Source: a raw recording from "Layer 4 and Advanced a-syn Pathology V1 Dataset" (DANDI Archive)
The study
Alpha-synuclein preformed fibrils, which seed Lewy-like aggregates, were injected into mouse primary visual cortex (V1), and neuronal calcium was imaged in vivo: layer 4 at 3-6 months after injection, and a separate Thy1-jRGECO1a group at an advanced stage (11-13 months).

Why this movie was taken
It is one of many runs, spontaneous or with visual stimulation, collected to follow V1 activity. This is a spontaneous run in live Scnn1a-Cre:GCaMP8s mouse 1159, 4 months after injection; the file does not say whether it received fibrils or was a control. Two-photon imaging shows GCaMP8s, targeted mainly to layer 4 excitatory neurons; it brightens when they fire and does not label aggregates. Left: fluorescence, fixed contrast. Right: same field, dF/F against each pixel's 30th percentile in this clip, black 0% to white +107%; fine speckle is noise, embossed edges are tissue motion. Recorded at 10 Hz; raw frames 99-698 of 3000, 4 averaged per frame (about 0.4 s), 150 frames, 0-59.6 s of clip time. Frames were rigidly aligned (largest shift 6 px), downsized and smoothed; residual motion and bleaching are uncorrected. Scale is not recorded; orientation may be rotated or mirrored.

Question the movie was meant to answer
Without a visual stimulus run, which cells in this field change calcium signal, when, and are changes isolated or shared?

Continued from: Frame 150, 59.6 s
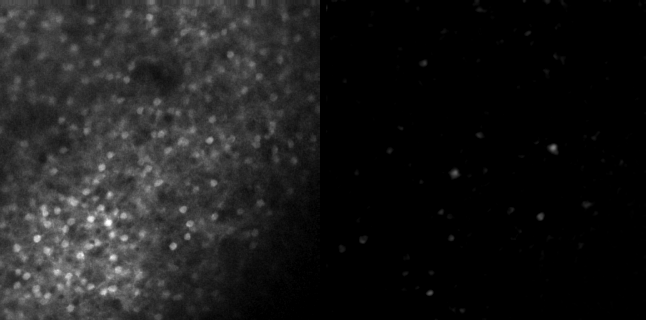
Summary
Layer 4 excitatory neurons receive thalamic and recurrent cortical input. Their spikes admit calcium, which GCaMP8s reports as brightening that outlasts the spikes. Over 59.6 s, this field combined sparse single-cell firing with repeated, broad neuropil rises, probably from common drive to dendrites and axons. Rises peaked near 0.8, 2.8-3.2, 6.4, 10.8-12.0, 15.2, 16.0, 17.2, 20.0, 21.2-23.2, 28.8-29.6, 32.0-32.8, 40.4, 43.6, 46.4, 48.0, 50.4, 54.8, 56.8 and 58.8 s, with a brief one at 35.2 s that tissue movement may explain. Most lifted the field by 9-27% over the preceding low, with no clear loss of size; later ones look weaker mainly because fluorescence declined slowly, by about a quarter, most steeply in the first 8 s. Deep lulls came near 19.2, 26.4, 33.2-34.4, 35.6-38.4, 41.6-43.2, 44.8 and 51.2-53.6 s, deepened by that decline.

Active neurons changed continually. A local subset beside the dark patch was strong from 20.0 to 23.2 s, a neuron beyond it burst at 32.0 s, one above the bright group at 41.6-42.0 s, a second neuron beyond the patch at 43.6 s, and two low bright-group cells at 55.2 and 56.8 s. A few somata remained raised at 59.6 s.

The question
Partly answered. Changes are both isolated and shared. Shared changes are mainly neuropil rises, which spread in similar proportion over the bright group, mid-field and dark patch; small groups of somata also brighten together, as at 4.8 and 10.8-11.2 s. Isolated changes are clearest in lulls: the cells raised at 25.6, 42.0, 44.0 and 55.2 s stand far above quiet neighbours. Active cells include some in the bright group, beside the dark patch, near the far edge and toward the dim margin. The movie does not give a complete list, because motion, focus, neuropil overlap and bleaching blur weak changes. It cannot establish spike timing, the source of the drive, or any effect of fibrils.

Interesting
1. Cells bordering the dark patch are repeatedly active together, including 20.8-23.2 s and 32.8-33.2 s, but start and stop separately. They may share input; vessel-linked motion is an alternative. Confidence is moderate for recurrence, low for connectivity. Neuropil-corrected correlations over all 3000 frames, then paired recordings, would test this.

2. Some neurons stay raised far longer than GCaMP8s decay after brief firing: the cell above the bright group from 41.6 to about 50.4 s, the burst neuron from 32.0 to about 36.0 s, and the second neuron beyond the patch from 43.6 to about 50.8 s. The last two dip and recover, which favours renewed firing over slow calcium handling, though field-wide rises coincide with several recoveries. Confidence is moderate. Targeted electrical recording during imaging would separate these, and treated and control animals could then be compared.

3. Neuropil rises recur throughout, and another spontaneous run of this mouse shows similar ones with very little lateral displacement, so sideways motion is unlikely to be the main cause. Typical cell bodies rise only about 0.7 times as much as the surrounding neuropil, which a simple change in illumination would not produce. In GFP-labelled V1, where calcium cannot contribute, fluorescence changed by only about 1% at running onset (PMC12119086), and neuropil activity is known to be coherent over at least 200 micrometres in layer 2/3 (PMC5519560). Layer 4 drive may follow arousal, but axial movement is not excluded. Confidence is moderate for a calcium origin, low for arousal. Pupil and running measurements with a calcium-independent reference fluorophore would test it.

